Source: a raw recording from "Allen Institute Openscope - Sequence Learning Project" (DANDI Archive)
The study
Head-fixed mice passively watch three 2 s greyscale natural movie clips (A, B, C) while several visual cortical areas are imaged before, during and after training on the fixed order A-B-C. It asks whether cortical neurons come to predict a learned sequence, and whether this is common to several areas.

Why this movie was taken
One of many recordings in the collection, not chosen for what it shows; it may be uneventful. Awake male mouse 683238 (100 days, Cux2-CreERT2;Camk2a-tTA;Ai93), first A-B-C training session on record, 66 min in, in the random-order block after 500 A-B-C repeats. Two-photon imaging of posteromedial visual cortex (PM), 161 µm deep. GCaMP6f in upper-layer excitatory neurons brightens when a cell fires. Left: fluorescence, fixed contrast. Right: same field, dF/F over each pixel's clip median, 0% black to 18% white, extra smoothing. Flickering speckle is noise. 142 frames, about 0.42 s apart (4 raw frames averaged), 0-59.32 s; pixel 1.19 µm. Motion-corrected by the authors. Onsets (s): grey -1.2, A 0.8, grey 2.8, A 4.8, grey 6.8, A 8.8, C 10.8, 12.9, B 14.9, grey 16.9, B 18.9, 20.9, grey 22.9, B 24.9, C 26.9, A 28.9, 30.9, grey 32.9, C 34.9-38.9, grey 40.9, C 42.9, A 44.9, C 46.9, grey 48.9-54.9, C 56.9, A 58.9. Running speed 0 cm/s throughout.

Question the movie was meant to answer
Does fluorescence in this field change over the minute, where, and is any change related to clips or grey screen?

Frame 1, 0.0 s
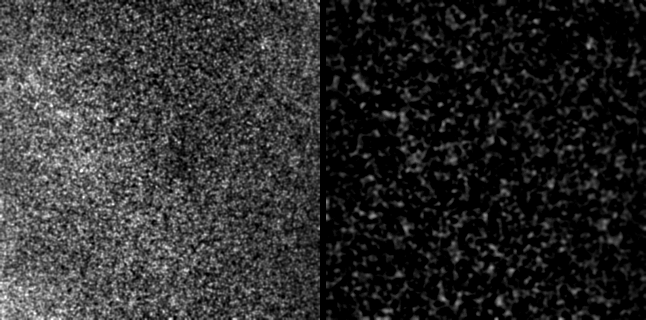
The tissue is upper-layer cortex in PM, a higher visual area that, from other work, receives input from primary visual cortex and the thalamus. Its excitatory neurons carry GCaMP6f: spikes open calcium channels, calcium binds the sensor, and the soma brightens within tens to hundreds of milliseconds, then fades over several hundred more. Firing here is usually sparse, and resting cells keep calcium low, so most remain dim. Single spikes can easily be lost in noise at this signal level.

The mouse has seen A-B-C 500 times, and random ordering now breaks that sequence. Neurons could respond to clip content, to violated expectation, or to internal state; one minute with few repeats can suggest these but hardly separate them. Running is absent, which removes one strong influence on visual gain, though arousal can still vary.

At this moment the screen has been grey for about 1.2 s, and the population looks quiet. The dF/F panel has only scattered speckle, with no compact, soma-sized patch clearly above it, even in the close-up. Baseline fluorescence is uneven, stronger toward one side of the field, probably from differences in expression, neuropil or optical access rather than current firing. Individual cell bodies cannot be resolved confidently, so silence is not proven.

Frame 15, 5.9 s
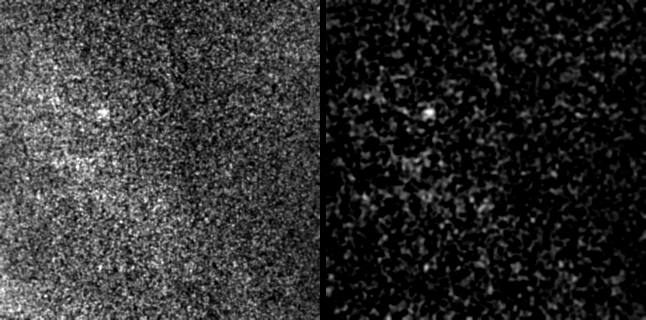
Two PM neurons fire in the same order during both presentations of clip A. The first is compact and bright at 1.3-1.7 s, 0.5-0.9 s into A, and again at 5.0-5.5 s, 0.2-0.7 s into the second A. The other follows: it stands well above the speckle at 2.1 s, 1.3 s into A, is nearly lost by 2.9 s, and reappears in the same place now, 1.1 s into the second A. Both spots are about 13 µm across, the size of a soma, and brighten by 10-15%. The quick loss fits a brief burst followed by calcium clearance and GCaMP6f unbinding.

Each cell is probably driven by a different moment of the clip, so a fixed A would produce the fixed order without any link between the cells. Two repeats could still coincide by chance, but in recordings of this field on the day before and the day after, a cell at the early cell's place also brightens about 0.6 s into A, which makes chance unlikely for that one. A third, much weaker soma-sized spot is raised at 2.1 s and now, too faint to judge alone.

Diffuse brightening near the active cells may be neuropil, but barely exceeds noise. Most of the population stays undetectably active, as expected for sparse coding. Repeating A breaks the trained order, yet both cells also fired on the earlier A, so surprise at the repeat is not needed.

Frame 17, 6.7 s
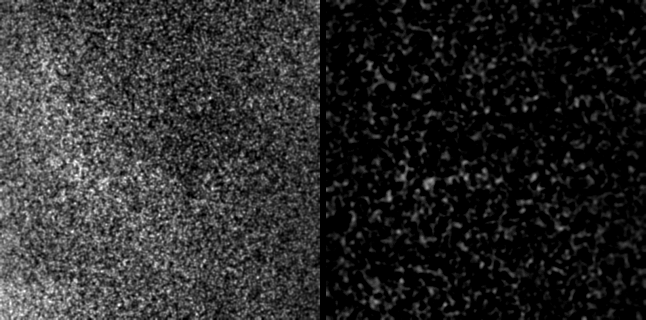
The PM neuron stops firing while clip A is still playing. Its soma remains bright at 6.3 s, about 1.5 s into the clip, then is lost in the noise by 6.7 s, just before grey is due. The end of the clip therefore cannot explain this fade, which fits a short burst tied to one part of A better than firing sustained until its offset. What ended the drive is not visible: the preferred feature may have passed, or inhibition or adaptation may have cut the burst short. The steep drop is plausible for GCaMP6f as calcium is pumped out and the sensor releases it, although a small axial shift could exaggerate it.

The weak, diffuse brightening seen with the burst has also faded by 6.3 s, so it gives no evidence of lasting population activity. A faint patch below the cell at 6.7 s is too close to the speckle to call firing.

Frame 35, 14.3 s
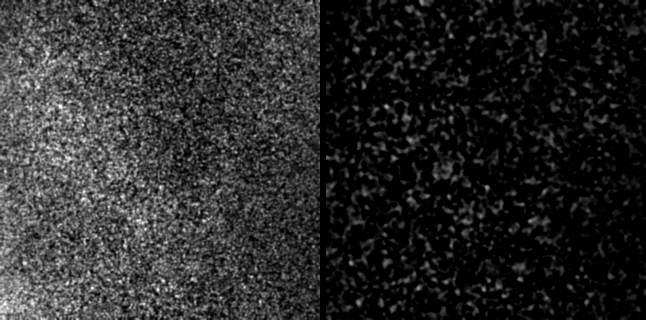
The two PM neurons that fired in the first two A clips both skip the third. Neither the early cell nor the later one rises above noise at any sample from 0 to 1.7 s into A, so their drive from the clip is unreliable from trial to trial, as expected if excitability, adaptation or internal state gates whether the same input reaches threshold.

A weaker cell does fire. At 10.1 s, 1.3 s into A, a small soma-sized spot brightens at the place that was faintly raised at 2.1 and 5.9 s, 1.1-1.3 s into the two earlier As. Three events at the same moment of the clip make it a better A-locked candidate than its brightness suggests. A diffuse patch nearby brightens with it, and had a weaker counterpart at 5.9 s; it may be neuropil driven by the same moment.

Another cell, near the field's edge, is clear at 8.4 s in grey, so it probably fired spontaneously. Both C clips pass without a clear burst, and a faint rounded patch at 14.3 s does not exceed noise. Field-wide signal climbs early in the clips and falls towards their ends, although it also rises in late grey at 8.0-8.4 s. Neuropil, axial motion or stray screen light could cause this.

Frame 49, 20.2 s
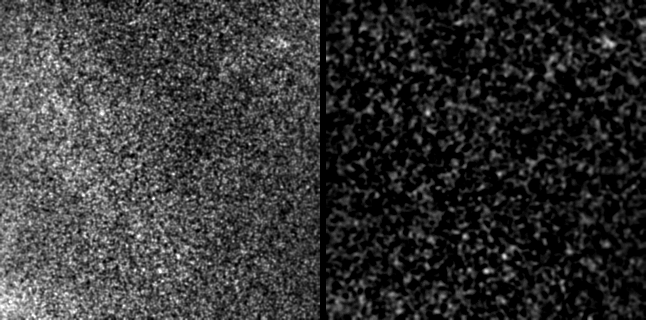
Three PM neurons become active at different times, and one of them is the later A cell, now firing without A. A cell at the field's edge is bright from 15.1 s, 0.2 s into the first B, to 16.8 s, and is gone by 17.2 s, just after grey returns. It stays undetectable throughout the second B, so its firing may have begun late in C, or its B response is unreliable.

The later A cell brightens weakly in grey at 17.2 s, forms a faint ring at 18.1 s, as expected when GCaMP fills the cytoplasm but not the nucleus, and peaks at 19.4 s, 0.5 s into the second B, before shrinking to a speck by 20.2 s. Because it started in grey, B cannot have triggered it, though B may have boosted it. Its activity here means that the moment in A is not its only drive: recurrent input or internal state can also bring it to threshold.

A third cell, far from these, is weakly raised at 19.8 s and clear now.

Weak brightening also spreads across the field during the second B. It is nearly uniform, so axial motion, widespread neuropil or stray screen light fits better than local firing. The 14.3 s candidate does not persist.

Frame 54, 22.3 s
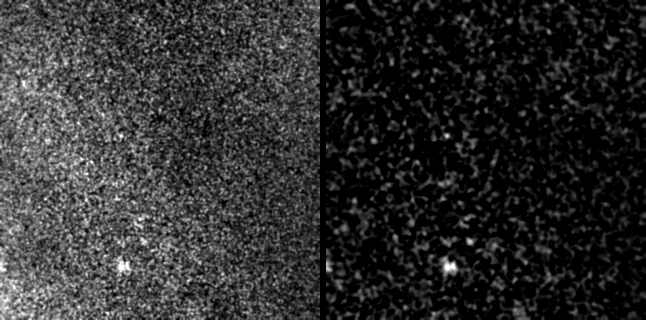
Two PM neurons fire in turn around the third clip B, and neither is cleanly locked to it. The first is the later A cell, which had shrunk to a speck at 20.2 s. It is only weakly raised at 20.6 s, flares at 21.0 s, about 0.1 s after B restarts, and is lost by 22.3 s. The flare comes so soon after B's onset that the burst probably began late in the second B, though 0.4 s sampling cannot fix its start. Counting its weak start in grey, this cell has now fired on and off for almost 5 s, far longer than its brief bursts in A, which points to a change in its excitability rather than to one visual feature.

The other neuron, well away from it, shows a weak, fluctuating signal from 21.0 s and becomes strongly bright at 22.3 s, 1.4 s into the clip. That fits a few spikes followed by a stronger burst as calcium accumulates. It was undetectable in the second B, so clip content alone does not explain it; repetition, arousal or spontaneous input could contribute.

The far cell seen at 20.2 s is lost by 20.6 s, returns clearly at 21.5 s and fades through 22.3 s. A narrow, bright spot near the field's edge appears at 21.9 s.

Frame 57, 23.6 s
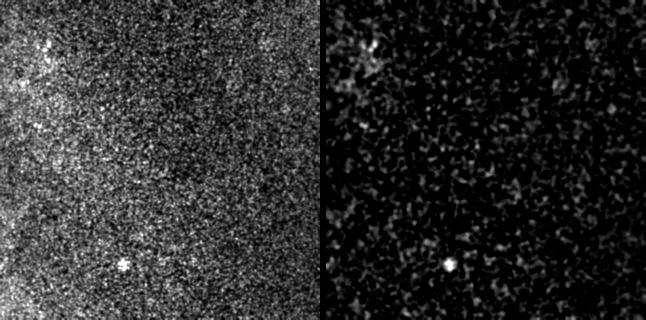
The neuron that became bright late in the third clip B keeps its calcium high after the image is gone. Its soma strengthens to a peak at 22.7 s, just before grey begins at 22.9 s. It is smaller but still bright at 23.1 s, and a compact, bright patch remains at 23.6 s, 0.7 s into grey. GCaMP6f usually dims substantially over such a gap, so spikes probably continue past clip offset, through recurrent input or lingering excitability. Slow clearance after an unusually strong burst could also contribute. Either way, this differs from the later A cell's bursts in A, which faded before or at the clip's end, though that cell too stayed active on and off from 17 to 22 s.

At 23.6 s a separate, irregular patch several soma-widths across brightens abruptly, with a few brighter points inside it. Its shape suggests neuropil, meaning dendrites and axons active together, perhaps with one or more somata. Being local, it is poorly explained by uniform axial motion, though uneven tissue movement remains possible. An offset response to grey is plausible, but this single frame cannot establish it.

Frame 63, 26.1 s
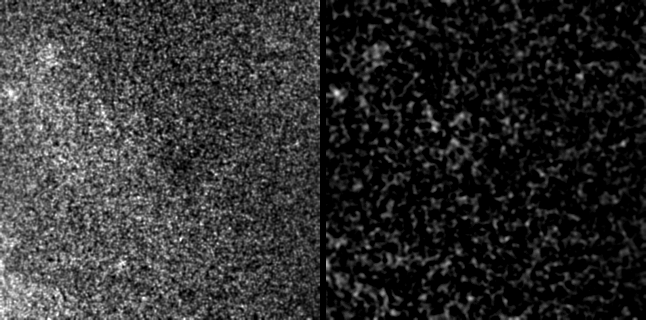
The PM activity around clip B's offset winds down only slowly through grey, while other neurons fire as B returns. The neuron that outlasted the third B dims at 24.0 s, rises again at 24.4 s, is low at 24.8 s, and is raised once more at 25.2-25.7 s with a ring-like outline. GCaMP6f clearing after one burst would only fall, so late spikes probably keep renewing its calcium. At 26.1 s, 1.2 s into the fourth B, it is close to baseline, though its strong signal last time came at 1.4 s.

The irregular patch first seen at 23.6 s is real local activity rather than a momentary tissue shift, since it persists and fades over about 2.5 s. A compact, probably somatic point dominates it at 24.0-24.4 s, leaving diffuse neuropil-like signal. A neighbouring spot peaks at 24.0 s in grey; it lies where the narrow edge spot brightened at 21.9 s, so it had been active on and off since mid-B. B's onset at 24.9 s does not revive the patch.

Two cells at the field's edge brighten in turn, one strongest at 25.2-25.7 s, the other at 25.7-26.1 s. The first was already weakly raised at 24.4-24.8 s in grey, so B did not start it. The second could be driven by B, but one event cannot show this.

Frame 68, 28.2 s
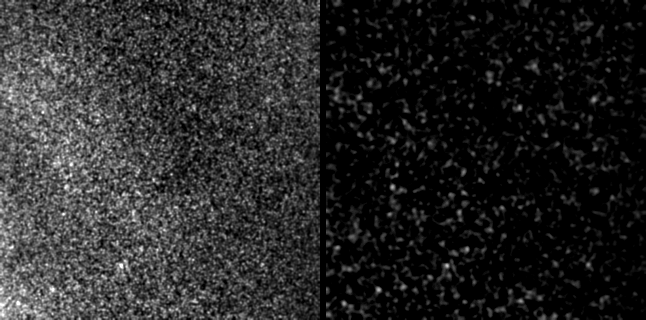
One edge neuron, the later of the two just described, fires strongly across the change from B to C, a trained transition. Its soma is clear at 25.7-26.1 s, strong at 26.5 s, 1.6 s into B, weak at 26.9 s, strong again at 27.3 s, 0.4 s into C, then fades and is nearly lost by 28.2 s. Two bursts, one late in B and one early in C, would fit, although a faint patch nearby also vanishes at 26.9 s, so a brief axial shift could have hidden one longer burst. Anticipation of C is not needed: in recordings of this field on the day before and the day after, a cell at this place responds in B and in C even when the other clip does not precede or follow, so it is probably driven by moments in each. It stayed silent in the first three Bs here, so the response is unreliable.

The neuron that outlasted the third B is active again: it is raised at 26.5 s, compact and bright at 26.9 s, and faint by 27.8 s. It has now been raised on and off since about 22 s, through B, grey, B and into C, so no single stimulus accounts for it; a spell of high excitability or recurrent drive fits better. By 28.2 s, mid-C, little activity stands out.

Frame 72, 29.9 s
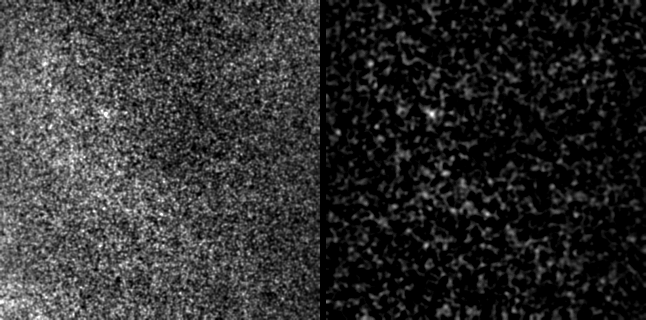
The later A cell fires again about 1 s into clip A, while the population is otherwise close to silent. It is the same neuron that fired 1.1-1.5 s into the first two As, to within a few micrometres. No compact signal stands out late in C or at A's onset at 28.9 s; the cell may begin to rise at 0.5 s, and by 29.9 s its small, bright soma is clear of the speckle in both raw fluorescence and dF/F. Its calcium rose within a sample or two, as expected for a short burst reported by GCaMP6f.

This third burst near the same moment of A favours drive from later clip content over a fast onset response. It is not a reliable response, since the cell skipped the third A and was also active in grey and B from 17 to 22 s. The early A cell, which preceded it in the first two As, stays silent this time, so the two cells do not depend on each other.

Speckle becomes slightly denser across the field from 29.0 s, near A's onset, as it did early in several earlier clips. Weak neuropil drive could do this, but slight axial motion or stray screen light is equally plausible.

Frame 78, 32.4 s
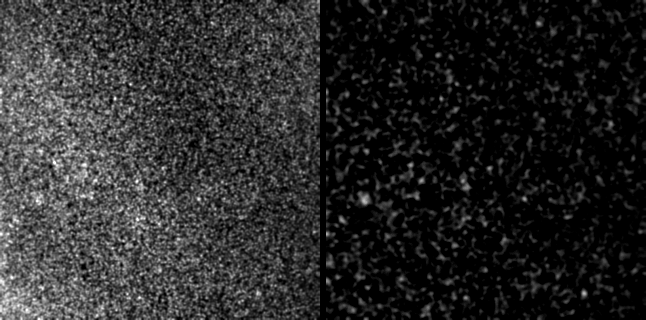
Three PM neurons with a history of firing in A are active across back-to-back A clips, each at its own time in the clip. The later A cell, bright since 29.9 s, is still bright at 30.3 s, 1.4 s into A, fades by 31.1 s, and stays undetectable throughout the second A. The early A cell does the reverse: silent in the first of the pair, it is strongly bright at 31.6-32.0 s, 0.7-1.1 s into the repeat, and lost by 32.4 s. Each cell thus keeps its place in the clip but skips trials independently, so adaptation to the repeat cannot explain both. A faint ring beside the early cell at 32.0 s may be a neighbour.

The weaker, soma-sized spot tracks A best. It brightens at 30.3 and 32.4 s, 1.4 and 1.5 s into the two clips, at the place that brightened at 2.1, 5.9 and 10.1 s, 1.1-1.3 s into the first three As. It has now been raised in all five As and falls between them, which chance would rarely produce, so it is probably a neuron driven by one late moment of the clip.

Another compact spot at 30.3 s is followed at 32.0 s by a diffuse patch around it, perhaps neuropil; their timing in A differs.

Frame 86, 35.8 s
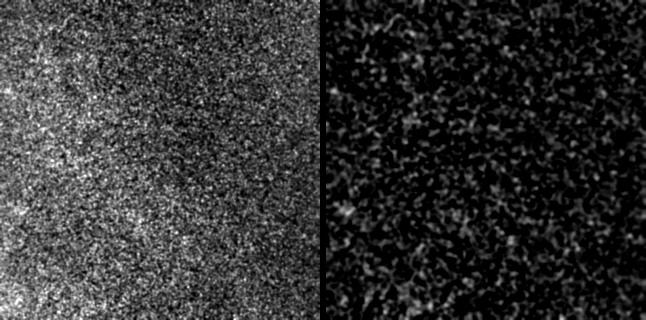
PM neurons fire in the grey gap after the repeated A, then a different cell becomes active as clip C begins. The late-A spot is weak by 32.8 s, before A ends. In grey, one neuron is compact and bright at 33.7-34.1 s (0.8-1.2 s after offset), then dims but stays weakly raised into the start of C. A second, far away, rises to a weaker peak at 34.1 s and is faint by 34.5 s. With no image change at that point, spontaneous or recurrent drive, or a delayed offset response, could explain them.

Another neuron, near the field's edge, is clear at 35.3 s, 0.4 s into C, and at 35.8 s. It was undetectable in late grey, so C may have driven it, but the same cell was bright at 8.4 s in grey, so it can also fire without an image. The edge cell that fired across the earlier B-to-C change is weakly raised at 35.8 s, 0.9 s into C.

Weak brightening also spreads across the field. Its level is ordinary in late grey and steps up by about 0.7% once C begins, as it has early in previous clips. It is nearly uniform, so widespread neuropil, axial motion or stray screen light fits better than local firing.

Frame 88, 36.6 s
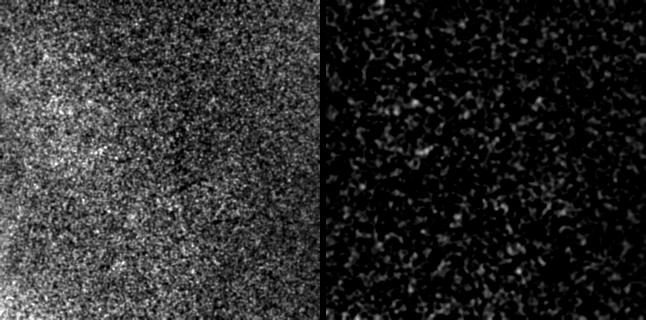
The edge neuron that became active early in clip C falls quiet while the clip is still playing. Its soma is clear at 35.8 s, only a faint, diffuse patch at 36.2 s, 1.3 s into C, and lost by 36.6 s. That fits a short burst followed by calcium clearance, with drive limited to the early part of C. Raw fluorescence also dims along that edge at 36.6 s, so a slight tissue shift may exaggerate the final loss.

A weaker, soma-sized patch well away from it is faintly raised at 35.8 s, clearest at 36.2 s and breaking up by 36.6 s. It may be a weakly active neuron. It lies far from the faint patch seen 1.4 s into an earlier C, so it does not repeat that one. A small elongated patch at 36.6 s is too brief to call firing.

The widespread weak brightening recedes by 36.6 s with C still on. It therefore does not simply track the presence of an image, but a rise early in the clip and a fall before its end is the course it has taken in most earlier clips, so it probably follows the clip's changing content or luminance.

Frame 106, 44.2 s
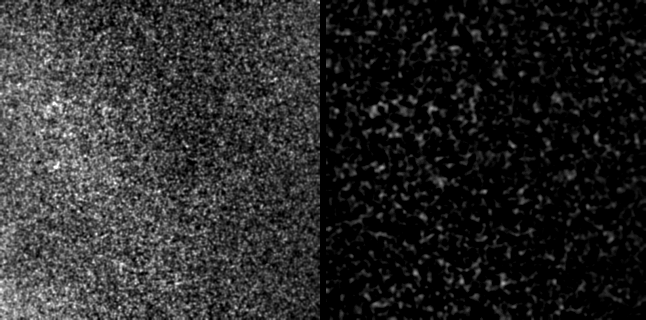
PM neurons fire briefly through two more clip Cs, grey and the start of another C, and one of them is a cell previously seen firing in A. The early A cell is clearly bright at 43.3-43.8 s, 0.4-0.9 s into C, a round soma in the same place. Its drive is therefore not exclusive to A; C may share a feature with A, or this may be chance firing. It is lost by 44.2 s.

Repeating C recruits no lasting population response. The edge neuron that fired early in the first C is raised again at 37.9-38.3 s, 1.0-1.4 s into the second C, but not in the third or fourth. Another soma-sized spot, weak at 37.0 s, is clear at 37.4 s, 0.5 s into the second C, and returns at 40.0 s, 1.1 s into the third. Neither keeps a fixed time in the clip, so tuning is unproven.

In grey, an irregular, elongated patch near the edge at 41.7-42.1 s is gone by 42.9 s. It lies at the site that peaked in grey at 24.0 s, so it is probably the same neuron or process, active spontaneously or after an offset; it was also active in B.

Field-wide signal again rises early and falls late in each C (higher at 37.9 s than at 40.4 s), while grey stays intermediate.

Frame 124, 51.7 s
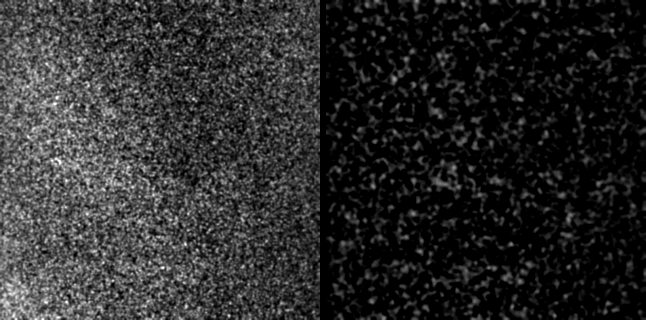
The late-A neuron gives its strongest burst so far as another clip A plays, and PM then stays sparse into a longer grey period. Its soma is compact and bright at 46.3 s, 1.4 s into A, and fading at 46.7 s. It has now brightened 1.1-1.5 s into all six As, the most reliable clip-locked firing in this field; with this many repeats, chance is a poor explanation. The early A cell is weak at this clip: a pair of bright points at 45.4 s, 0.5 s into A, includes its site. The cell that fired 1.0-1.5 s into three earlier As stays silent.

Other compact spots appear in different places: late in A (46.7 s), 1.1 s into C (48.0 s) and 1.2-1.6 s into grey (50.1-50.5 s). The last spans two samples with no image change, so if it is a neuron it probably fired spontaneously.

Going from A to C skips the trained B, yet no broad surprise response follows. Field-wide signal is lowest late in A, as in earlier As, and recovers early in C, then stays nearer its middle level in grey. This again follows the clip, though nearly uniform change can come from stray screen light as well as neuropil. A faint diffuse patch at 51.7 s is too weak to call activity.

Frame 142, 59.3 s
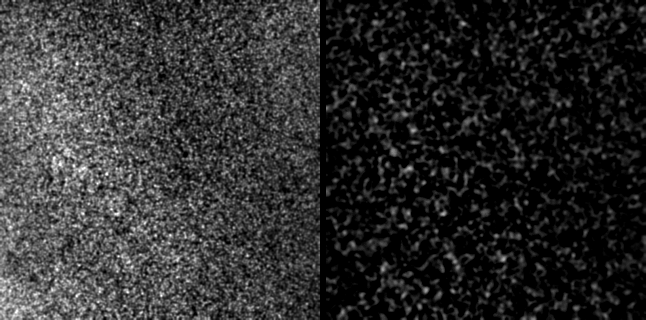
A PM neuron or process near the field's edge is active deep in the long grey period. A roughly soma-sized patch is raised from 54.7 s, clear at 55.1-55.5 s and gone by 56.8 s, starting nearly 6 s after the last clip, too late for a simple offset response. It lies at the site active in grey at 24.0 and 42.1 s. That site also brightened in B, so it is better described as spontaneously active than as tuned to grey. Recurrent input or a change in internal state could drive it.

A weaker patch at 56.8 s just precedes C, so C cannot have caused it. During C, the edge cell that fired across the earlier B-to-C change is raised at 57.2 s, 0.3 s into the clip, and again at 58.5 s, and a spot cut by another edge of the field flashes at 57.2 s. The cell seen in two earlier Cs at 37.4 and 40.0 s is weakly raised at 58.1 s. By 59.3 s, 0.4 s into A, nothing clearly exceeds the speckle; the late-A neuron's time in the clip is not reached.

Over the minute, firing is local, brief and sparse, in both clips and grey. One weak neuron marks the same late moment of all six complete As, and an early-A cell fires in most of them; no sustained population change or clear sequence-violation response emerges.

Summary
PM's upper-layer excitatory neurons combine visual and recurrent input. Their spikes admit calcium, which brightens GCaMP6f briefly before it clears. Here firing was sparse: single somata about 13 µm across brightened by 5-17%, mostly for about a second or less, while most cells stayed undetectable. Three neurons fired repeatedly in A, each at its own time: an early cell (0.2-1.1 s in; strong in three of six complete As, weak at 45.4 s), a later cell (1.0-1.5 s; three of six), and a weak but steady one (1.1-1.5 s; all six, strongest at 46.3 s). The first two also fired outside A, the early one in C (43.8 s), the later one in grey and B (17.2-21.9 s). Activity was densest from 15 to 28 s: one neuron stayed raised on and off from about 22 to 28 s through B, grey, B and early C, and a local patch, probably neuropil with a soma, faded over about 2.5 s. One site near the edge was active in grey at 24.0, 42.1 and 55.1-55.5 s, and also in B.

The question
Largely answered. Fluorescence changes, in scattered somata and a few patches, with no sustained rise or fall across the minute. Part of the change is related to A: the weak cell's response at 1.4 s is stronger than any found when stimulus labels are shuffled, and so is the early cell's at 0.6 s. In recordings of the same field a day before and a day after, a cell at the early cell's place also fires about 0.6 s into A. Links to B and C are weaker: an edge cell fired late in one B and early in some Cs (26.5-27.3, 35.8, 57.2 s), with similar preferences on the other days. Firing also occurred in grey (33.7-34.1 and 54.7-56.0 s). Field-wide signal rose early and fell late in all 19 complete clips by roughly 0.5%, and not in grey. No population-wide response to broken order is evident, but few repeats and noise cannot exclude one.

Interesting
1. Three cells mark successive moments of A but skip trials independently. Each is probably driven by one moment of the clip, with variable gain; in V1, movie responses are sparse episodes stable in time but not in gain (PMC8397750). Confidence is high for the weak cell's timing, high for the early cell, low for the later one. Shuffle or reverse the clip's frames: feature drive should follow the content, elapsed-time drive should not. The weak cell's response was not found at its place on the other two days, perhaps from a different depth or changed gain.

2. One neuron outlasted B by several seconds (22-28 s), and the later A cell fired from grey into B (17-22 s). Spells of raised excitability or recurrent drive could do this. Confidence is high for the persistence, low for the cause. Compare pupil size and simultaneous cell-attached spikes to separate state, late spikes and slow clearance.

3. The field-wide signal follows the clips. Visually driven neuropil is known in V1 (PMC5519560), but here the change is nearly uniform, almost as strong over blood vessels and independent of baseline brightness, so stray screen light fits at least as well. Confidence is high for the timing, low for the source. Repeat it with the laser off, which leaves only stray light.

